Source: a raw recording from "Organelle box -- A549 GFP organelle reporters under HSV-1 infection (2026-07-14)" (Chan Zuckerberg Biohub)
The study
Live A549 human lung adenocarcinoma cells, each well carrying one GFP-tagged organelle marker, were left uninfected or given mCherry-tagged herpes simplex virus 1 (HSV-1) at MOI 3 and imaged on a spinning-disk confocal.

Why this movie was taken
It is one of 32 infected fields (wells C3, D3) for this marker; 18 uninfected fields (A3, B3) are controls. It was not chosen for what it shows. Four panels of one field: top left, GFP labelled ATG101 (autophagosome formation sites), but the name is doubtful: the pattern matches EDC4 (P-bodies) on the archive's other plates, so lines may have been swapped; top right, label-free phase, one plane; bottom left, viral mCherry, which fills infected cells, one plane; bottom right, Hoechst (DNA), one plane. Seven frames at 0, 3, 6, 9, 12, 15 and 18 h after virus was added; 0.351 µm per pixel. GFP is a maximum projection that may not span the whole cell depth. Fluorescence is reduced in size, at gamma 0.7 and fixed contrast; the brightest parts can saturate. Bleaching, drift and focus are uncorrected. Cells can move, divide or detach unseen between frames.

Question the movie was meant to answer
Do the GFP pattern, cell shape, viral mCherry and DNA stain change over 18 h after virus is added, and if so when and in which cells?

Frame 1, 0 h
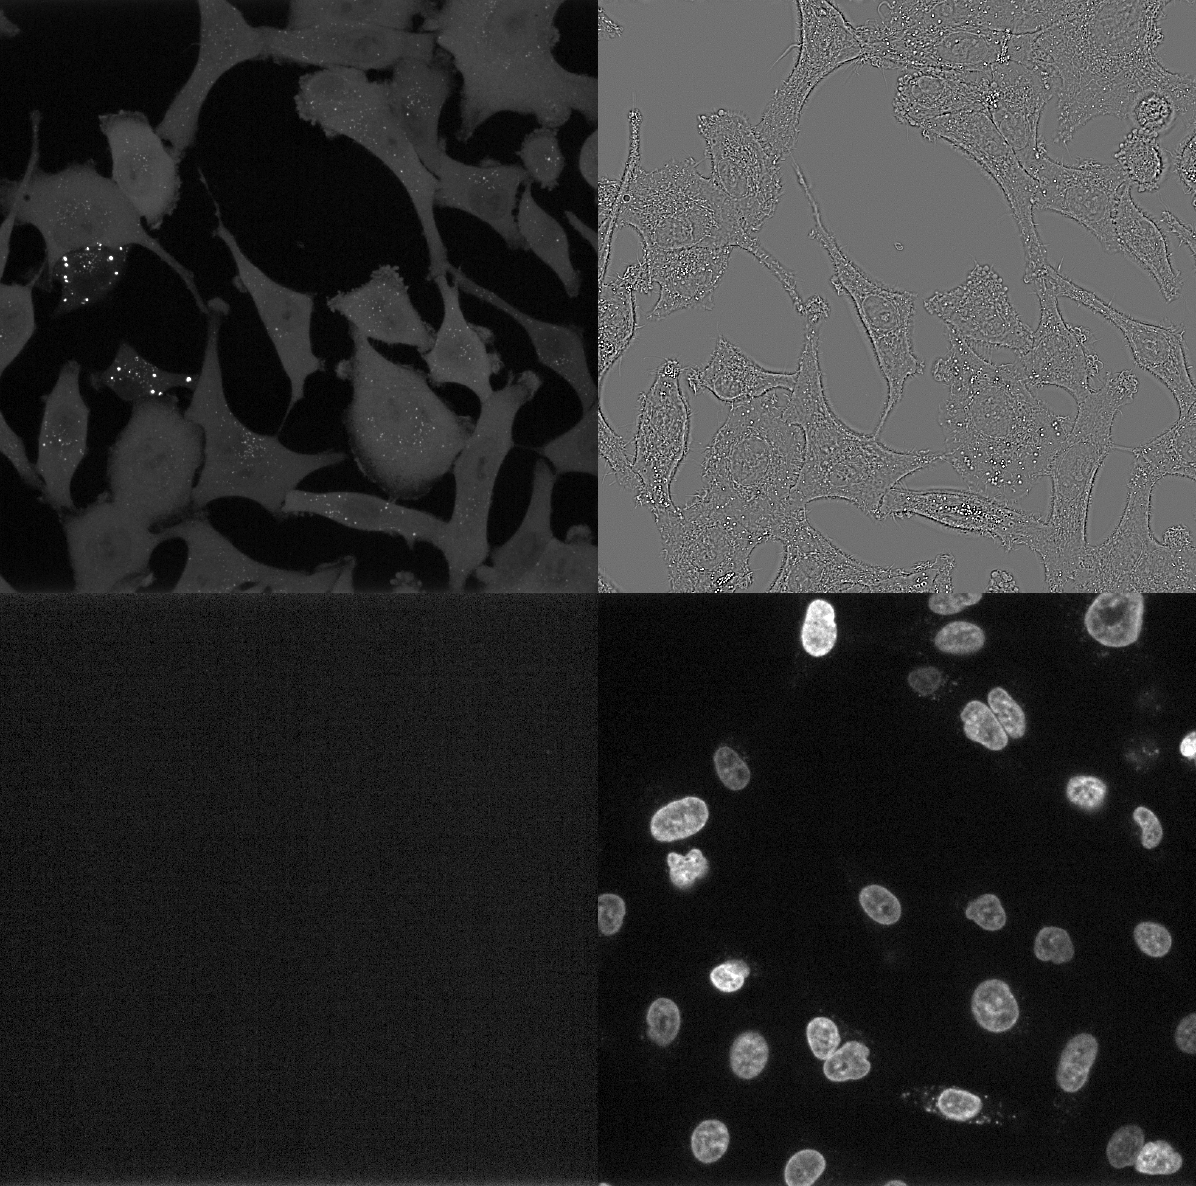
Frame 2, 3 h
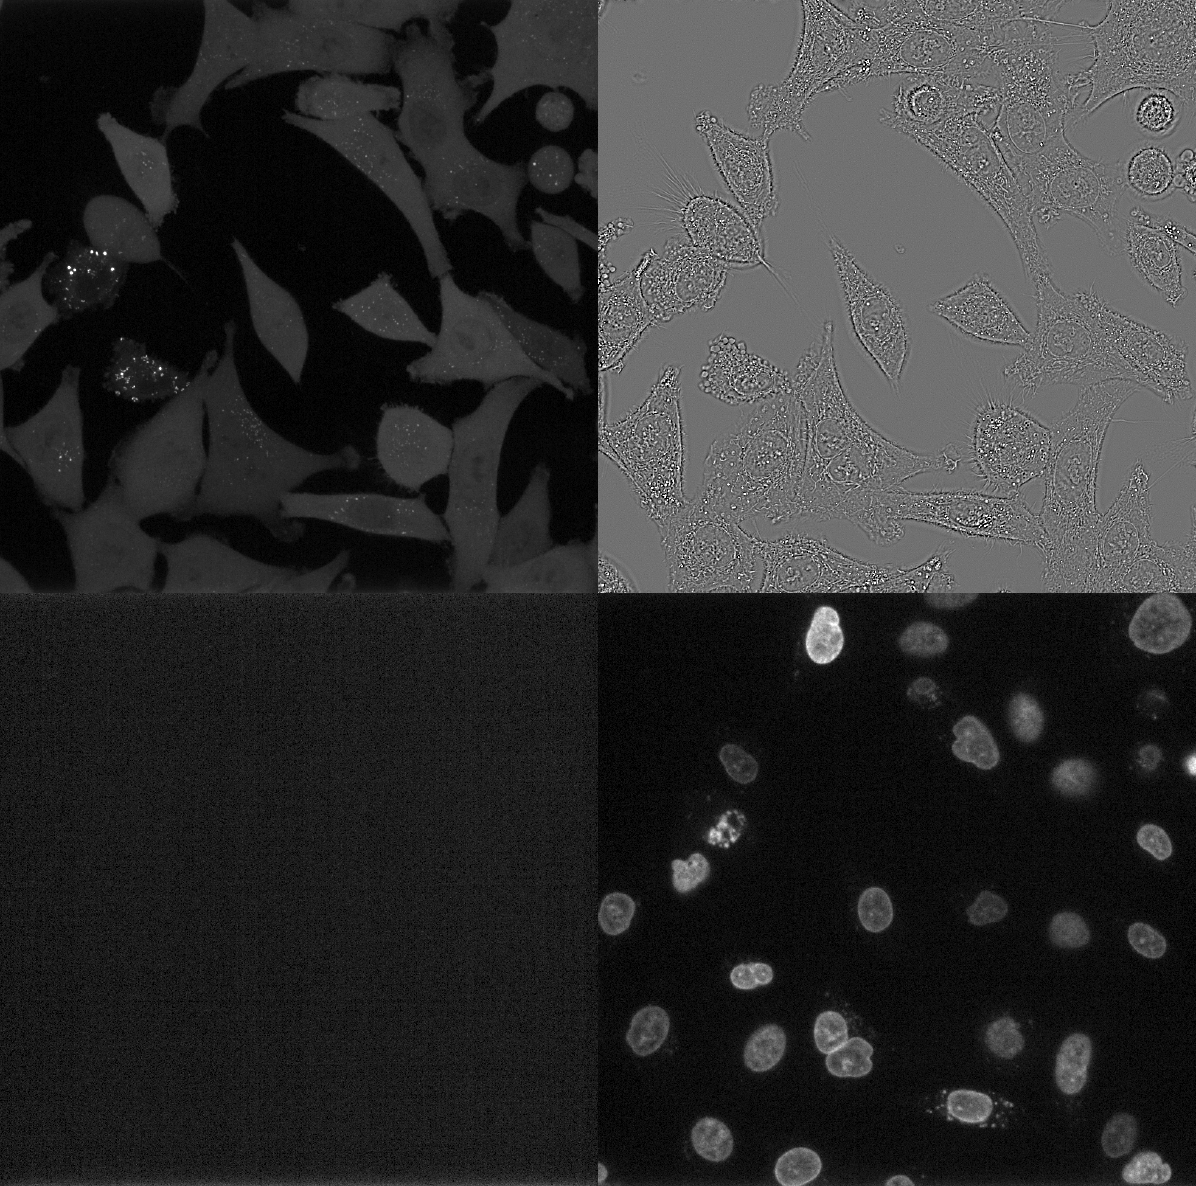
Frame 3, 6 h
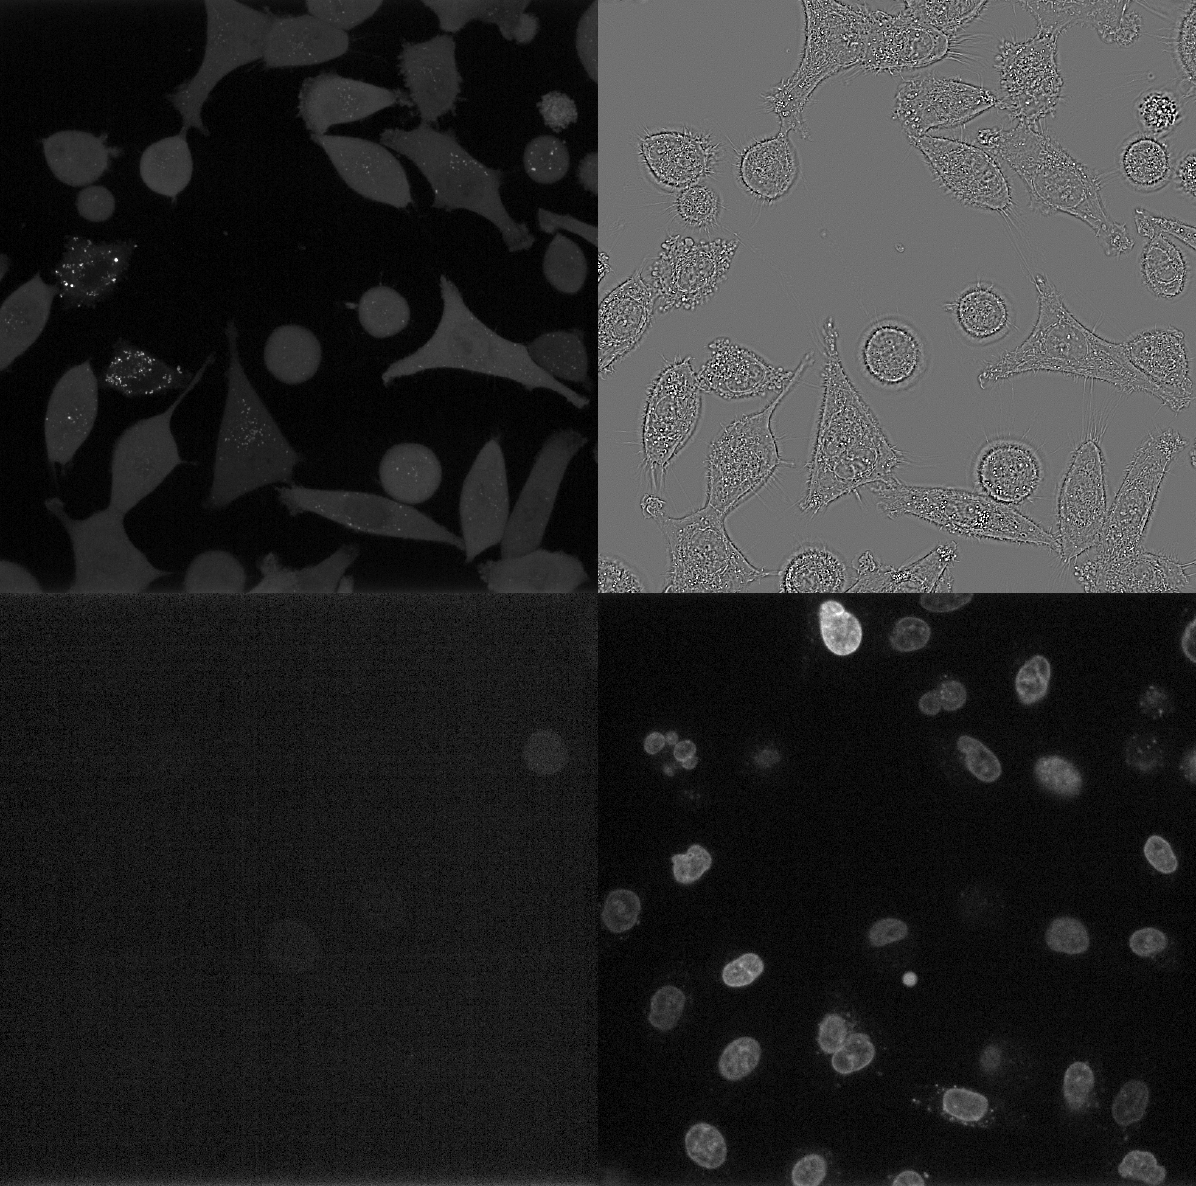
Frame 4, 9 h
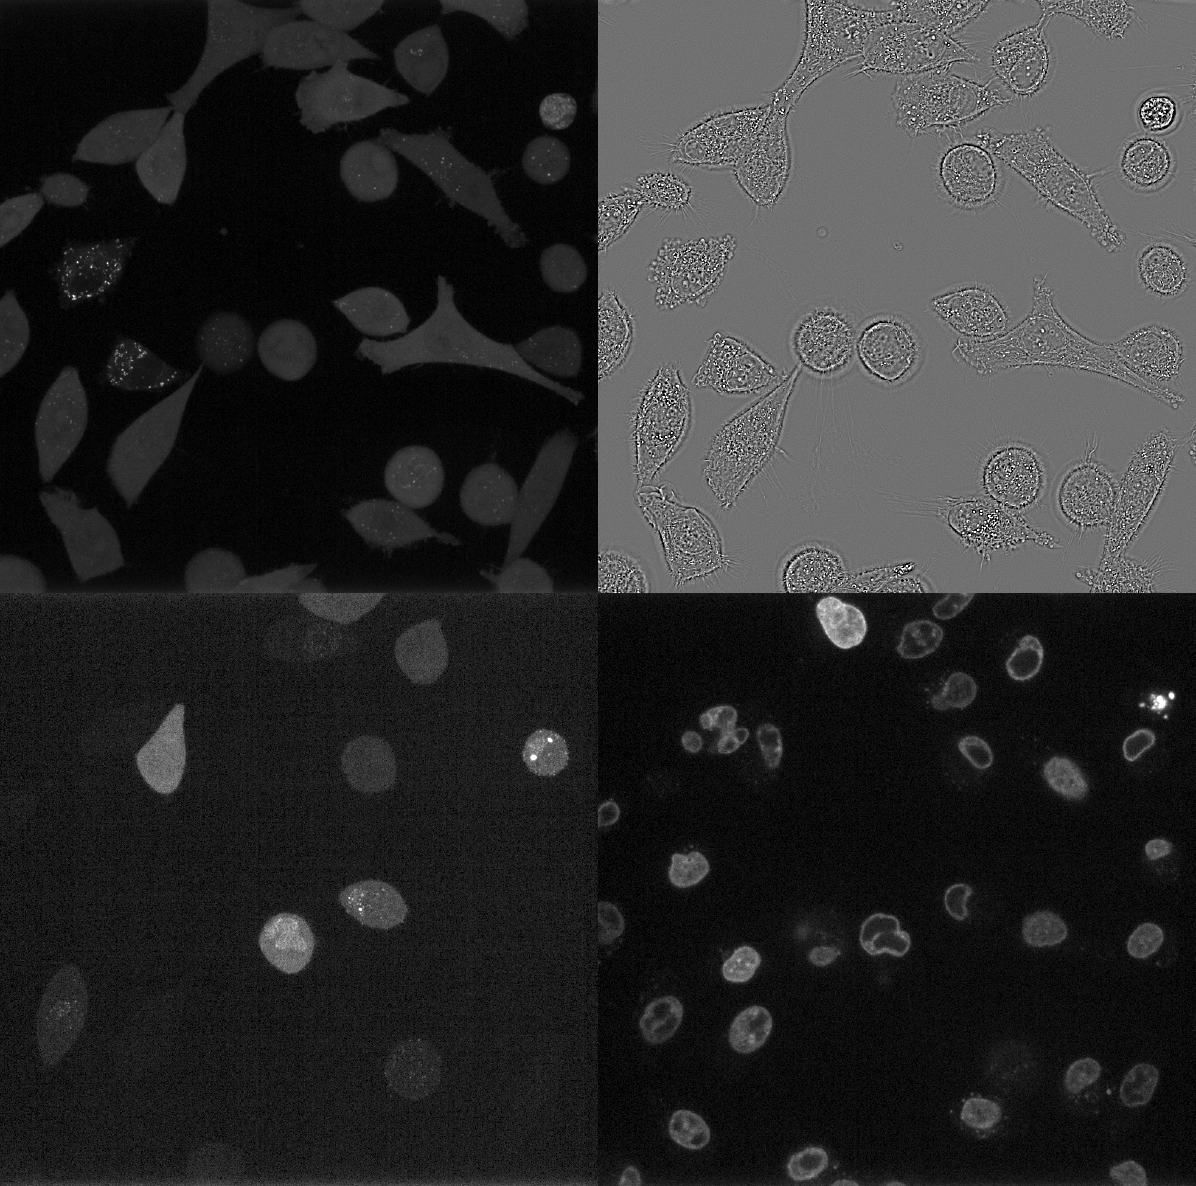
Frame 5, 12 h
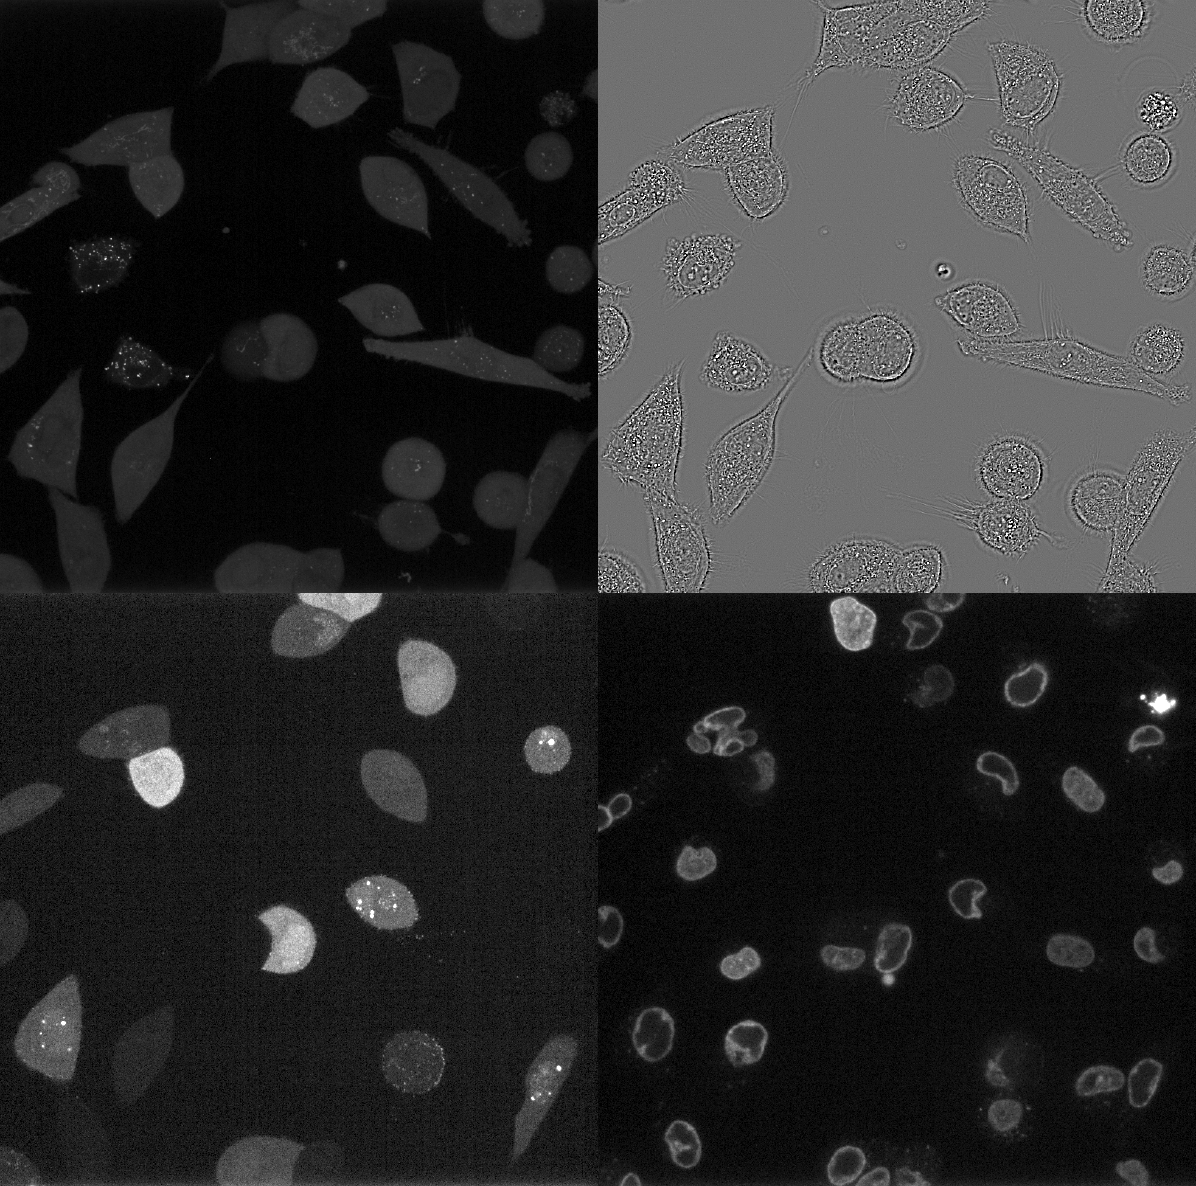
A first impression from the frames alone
Cells with large GFP condensates at 0 h stay without diffuse viral mCherry and keep filled nuclei for 18 h. Frames: both cells hold large bright GFP granules before any viral expression, and neither gains clear diffuse mCherry or loses interior Hoechst, while about 24 of roughly 35 cells become positive, including neighbours close by. The notes record two similar negative cells in a well D3 field and the same cell type in uninfected wells. Inference: a pre-existing state (stress, translational arrest, an antiviral state or poor entry) could both condense the GFP protein and restrict HSV-1. With roughly a third of cells negative anyway, two to four cells could be chance.

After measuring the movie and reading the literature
Four granule-rich cells lack clear viral signal
All four cells that began with large glowing granules in two infected fields showed no clear viral protein by 15 to 18 hours, but so did 19 of 66 other cells there, the four are two adjacent pairs, and similar cells exist without virus, so the data cannot tell resistance from shared chance.

Tests that the claim of restriction needs come first: blind scoring of all 32 infected fields, matching for size and density, and stains for virus entry and stress. None was run. What follows rests on 4 infected and 2 control movies.

Seen: two of two granule cells in the main movie stay at mCherry background to 18 h (+0.6 and +1.3 against a blank SD of 0.97) with filled nuclei. At 0 h they stand apart, scoring 0.79 and 0.49 against a median of 0.07. In D3_6 two of two similar cells are below threshold at 15 h. Together 4 of 4 are negative, against 19 of 66 other cells in these two fields. Were the cells independent, the chance would be 0.008. But they are two adjacent pairs; as two events it is 0.07 to 0.10, and the finding was chosen after seeing the outcome. These numbers neither show nor exclude restriction.

Such cells also exist without virus. A3_4 has a group of them at every time point, which speaks against a brief stress. Grouping and dim cytoplasm suggest a subclone or carry-over from another GFP line; the record itself doubts the line's name. Kinship and identity are inferred. The class is less sharply separate in D3_6 and B3_6.

The D3_6 pair may be infected late: rounding, crescent nuclei, and core mCherry of +2.8 and +2.7 at 15 h after at most +1.23. Against this, one blank disk reached +4.4, a granule-free negative cell reads +2.2 against the pair's +2.6 and +2.2 in disks, and nuclear rim/core overlaps widely between positive and negative nuclei there. In the main movie nothing points to late expression except a rim of specks on one cell. Its pair loses half its diffuse GFP while the control class stays about level, so it may not be untouched; the cause is untested.

Could processing produce it? GFP is a maximum projection, which can stack granules, especially in round cells; and the unknown black point inflates scores of dim cells. Neighbours in the same frame share both, so the class is unlikely to be made by them. mCherry is one plane, so weak expression can be missed. Three-hour sampling hides divisions, and the opened movies are an excerpt.

Nearest opened paper: PMC6570482, 45% of exposed cells ICP4-negative, so silent cells are expected. PMC5750403 (abstract) ties outcome to cell cycle, which sisters would share. A link between granules before infection and HSV-1 onset was not found in my searches, and remains a lead at about 15%.

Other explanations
A lasting property of the granule cells that delays or reduces HSV-1 expression: about 18%. For: 4 of 4 negative. Against: two pairs only, and 19 of 66 others are the same without granules.
Transient stress or translational arrest that condenses GFP and blocks virus: about 5%. Against: same cell type for 18 h without virus, n = 1 control field of 2. No stress marker or translation readout.
Cell-cycle or recent-mitosis state shared by sisters: about 20%, overlaps with the best explanation. For: published effect (abstract). No cell-cycle readout; division before frame 1 is unseen.
No virus reached the main pair: about 35%, overlaps with the best explanation. For: background mCherry, filled nuclei. Against: diffuse GFP halves (10.9 to 5.3 and 5.8) while it stays about level in A3_4 (20.1, 14.9, 19.4 to 19.4, 16.2, 14.3, 16.8), but secreted factors or focus could do this.
mCherry missed by the single plane: about 5%; nuclei are in the same field plane.
Granule class as display artefact: below 5%; neighbours share the frame and scale.

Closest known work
PMC6570482 (opened at passages), the nearest: 45% of fibroblasts exposed to HSV-1 were ICP4-negative, thought to be abortive, and viral expression falls with cell-cycle score. Same: many silent cells, host state matters. Differs: no RNA granules, other cells and reporter.
PMC6513825 (opened at passages): review; HSV-1 listed as inhibiting P-bodies through ICP27 (unpublished data). Same: HSV-1 and P-bodies. Differs: granules as consequence, not predictor.
PMC5750403 (not opened, abstract): cell cycle accounts for 60% of HSV-1 success; most infected cells that passed mitosis became nonpermissive. Same: state sets outcome in single cells. Differs: no granules.
PMC9876383, PMC8547432 (not opened, abstracts): KSHV disassembles P-bodies; other virus.
Left as new, if real: granules before infection marking cells with late HSV-1 onset. Not found in these searches.

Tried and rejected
Tests needed and not run (call budget spent, or impossible here): blind 0 h score against outcome in all 32 infected fields (only 4 opened); matching for size and local density; tracking every granule-free cell for onset; virus entry, ICP4 and stress stains; line identity.
Watershed segmentation merged cells and gave no mCherry background; replaced by hand-placed, non-blind disks.
High granule scores at frame edges, on dead cells and very dim GFP were not counted.
Granule number and half-maximum area showed no consistent change. Median granule peak fell in the four infected cells (195 to 58, 182 to 30, 155 to 53, 167 to 22), but also in the two control regions (143 to 73, 179 to 142), which are not single cells. Cell area was not measured in controls, so my earlier wording that shrinkage exceeds the control is withdrawn.
A dim granule-bearing cell in C3_9 is negative (+0.1) but scored only 0.16 at 0 h and was left out; counting it would favour the link (5 of 5).
Division of granule cells in A3_4 is suggested, not shown.

